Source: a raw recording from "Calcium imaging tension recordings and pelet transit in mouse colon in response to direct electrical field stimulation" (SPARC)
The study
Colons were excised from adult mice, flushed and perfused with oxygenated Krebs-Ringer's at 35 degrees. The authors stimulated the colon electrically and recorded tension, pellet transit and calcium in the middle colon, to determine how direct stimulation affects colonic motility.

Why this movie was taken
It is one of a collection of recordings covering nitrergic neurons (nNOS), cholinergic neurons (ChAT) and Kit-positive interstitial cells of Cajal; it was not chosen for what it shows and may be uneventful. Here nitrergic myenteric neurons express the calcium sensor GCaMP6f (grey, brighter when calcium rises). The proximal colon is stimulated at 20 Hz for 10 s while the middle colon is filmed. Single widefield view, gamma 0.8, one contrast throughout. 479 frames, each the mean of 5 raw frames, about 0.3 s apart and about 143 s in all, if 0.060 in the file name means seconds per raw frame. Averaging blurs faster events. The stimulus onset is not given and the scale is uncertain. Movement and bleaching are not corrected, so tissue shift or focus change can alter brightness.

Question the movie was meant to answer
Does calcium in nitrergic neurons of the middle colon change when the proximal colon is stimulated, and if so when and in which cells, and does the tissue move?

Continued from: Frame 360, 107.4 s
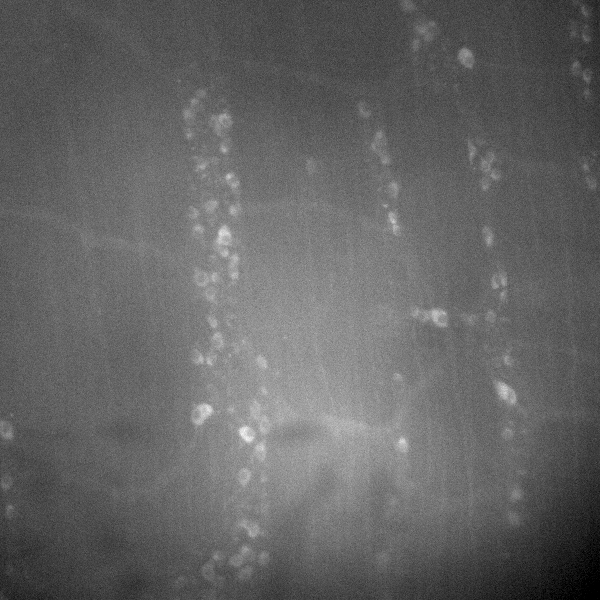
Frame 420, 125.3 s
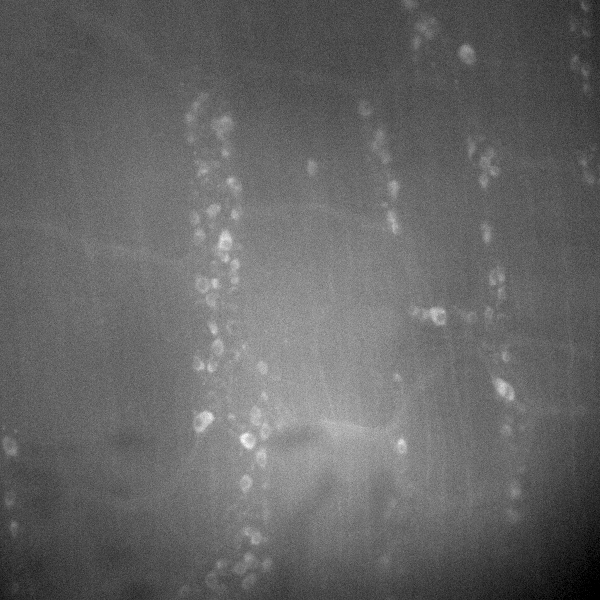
The nitrergic network continues sporadic activity in small numbers of cells. One small neuron in a cluster of the row opposite the largest ganglion begins to brighten by 113.4 s, stands out at 116.4 and 119.4 s, and is back among its neighbours by 122.4 s; the soma beside it brightens more weakly over about the same seconds, while others in the cluster stay steady. Their brightness survives a large slide, so this is probably a genuine calcium transient shared by two adjacent cells, perhaps through common synaptic input, though some glow from the brighter cell could add to its neighbour. A soma at the lower end of the middle row brightens from 110.4 to 112 s beside an unchanged neighbour. A small early responder in the middle of the largest ganglion, which had been silent since about 50 s, brightens again at about 115.8 and 123.5 s. No linking bundle brightens in step, so no volley recurs, and spontaneous or local input is likelier than a late stimulus effect.

The creep across the rows has almost stopped. The wall slides along them modestly around 110–112 s and more strongly by 119.4–120 s, then largely springs back. In the larger slide the largest ganglion now travels about twice as far as the opposite row, reversing the earlier shear: successive contractions probably pull from different bands of muscle.

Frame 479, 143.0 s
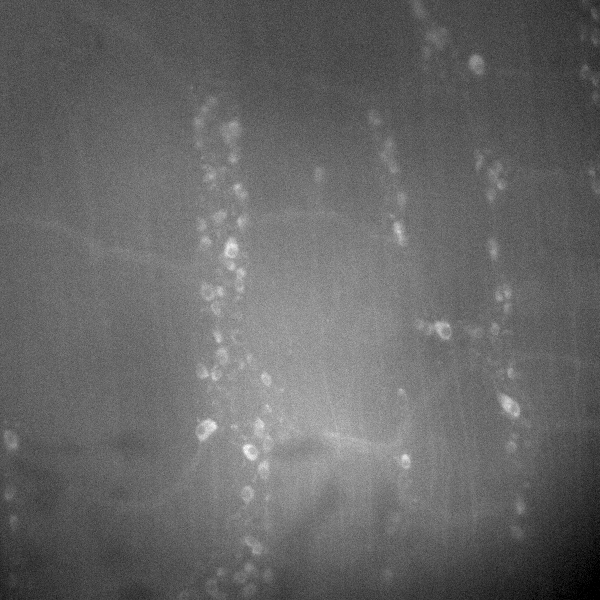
The wall is contracting in recurring pulses while the nitrergic neurons stay near their resting state, with only isolated flickers. The rows slide along their axes and spring back by 131.3 s, then slide farther by 137.0 s and return only partly. Counting back, such slides have recurred about every 8.5 s since the post-stimulus contraction eased, regular enough to suggest a spontaneous rhythm. Interstitial cells could pace it, although submucosal ones in mouse colon fire faster, near 15 per minute (PMC7806270).

By 143.0 s the row opposite the largest ganglion has moved about twice as far as that ganglion, while neurons beyond its other side moved slightly the opposite way. Upper neurons also shifted across the rows more than lower ones, so this time the patch has rotated by about 1–2 degrees as well as sheared.

The small soma in the middle of the largest ganglion flashes again near 131 and 139 s, another above it near 130 and 138 s, and the lowest cell of the cluster in the opposite row near 126 s. They brighten while neighbours stay steady, so they are probably genuine transients. No linking bundle brightens and no second volley follows. Elsewhere upper somata blur as lower ones sharpen around dark nuclei, so tilt explains most other brightness changes. The brightest cells' rims persist over 90 s after axonal calcium fell, favouring high sensor expression over slow clearance, although tonic activity remains possible.

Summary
Nitrergic neurons in the myenteric ganglia of the middle colon send axons through connecting bundles and probably into circular muscle. Their calcium follows firing and can activate nNOS, whose nitric oxide relaxes muscle. Until about 37 s there was no network response: a few single neurons flickered spontaneously and the wall made irregular excursions. At about 37 s the bundles and fine axons brightened together across the field. The earliest somata rose with them and others joined over about 6 s, most holding a plateau to about 49 s, though a few fell back early. During this time the wall lay almost still. Axonal calcium then fell by more than half within a second, while somata recovered more slowly. From 52.7 s the wall was pulled quickly along the gut, and the patch shortened in both directions until about 58–60 s. It then re-expanded, and the pull reversed at about 67 s. Later the wall slid roughly every 8.5 s, and only isolated neurons signalled. By 143.0 s the network was close to its starting position and brightness.

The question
Largely answered. Calcium clearly rises once, from about 37 to 49 s. It rises in linking bundles and fine axons across the field and in many but not all somata in several ganglia, including large cells in the largest ganglion and solitary neurons. The 0.0 and 45.8 s frames show the contrast best. The response lasts about 12 s on this clock against a 10 s train; the assumed frame time may be about a fifth too long, or firing may outlast the train. There is no onset marker, but four sister recordings, two nitrergic and two cholinergic, brighten at nearly the same recording time, so the link to stimulation is strong. In all five recordings the tissue is quiet during the response and moves fast within seconds after it, so the later pull is probably evoked although spontaneous movements came before. Motion, focus and display saturation prevent reliable amplitudes or a full list of responders.

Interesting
1. Axons switch on and off together, while somata respond selectively, starting from about 37 to 43 s and later in a few. Axons may be driven directly, including by electrical spread, with somata recruited synaptically or by backward-invading spikes. The difference is fairly certain, its cause is not. Compare responses under hexamethonium, under tetrodotoxin and after cutting the gut between stimulation and recording sites.

2. The wall is still while nitrergic axons are active, and the strong pull begins about 3 s after their calcium falls. The sequence recurs in sister recordings, so it is fairly secure; the cause is not. Release from inhibition is plausible, since blocking nitric oxide signalling enhances contractions in mouse colon (PMC6416298), but cholinergic neurons also respond. Record tension, vary train length, and separately block nitric oxide synthesis, P2Y1 receptors and muscarinic receptors.

3. Two small neurons of the largest ganglion flicker before the stimulus, respond strongly, then show no clear transients until about 77 and 113 s. This may be post-activation silence or loss of spontaneous drive. The transients are probably real; the silence is less certain because focus changes, and no locking to the wall's rhythm was convincing. Repeat with a calcium-insensitive fluorophore and with muscle paralysis and synaptic block.

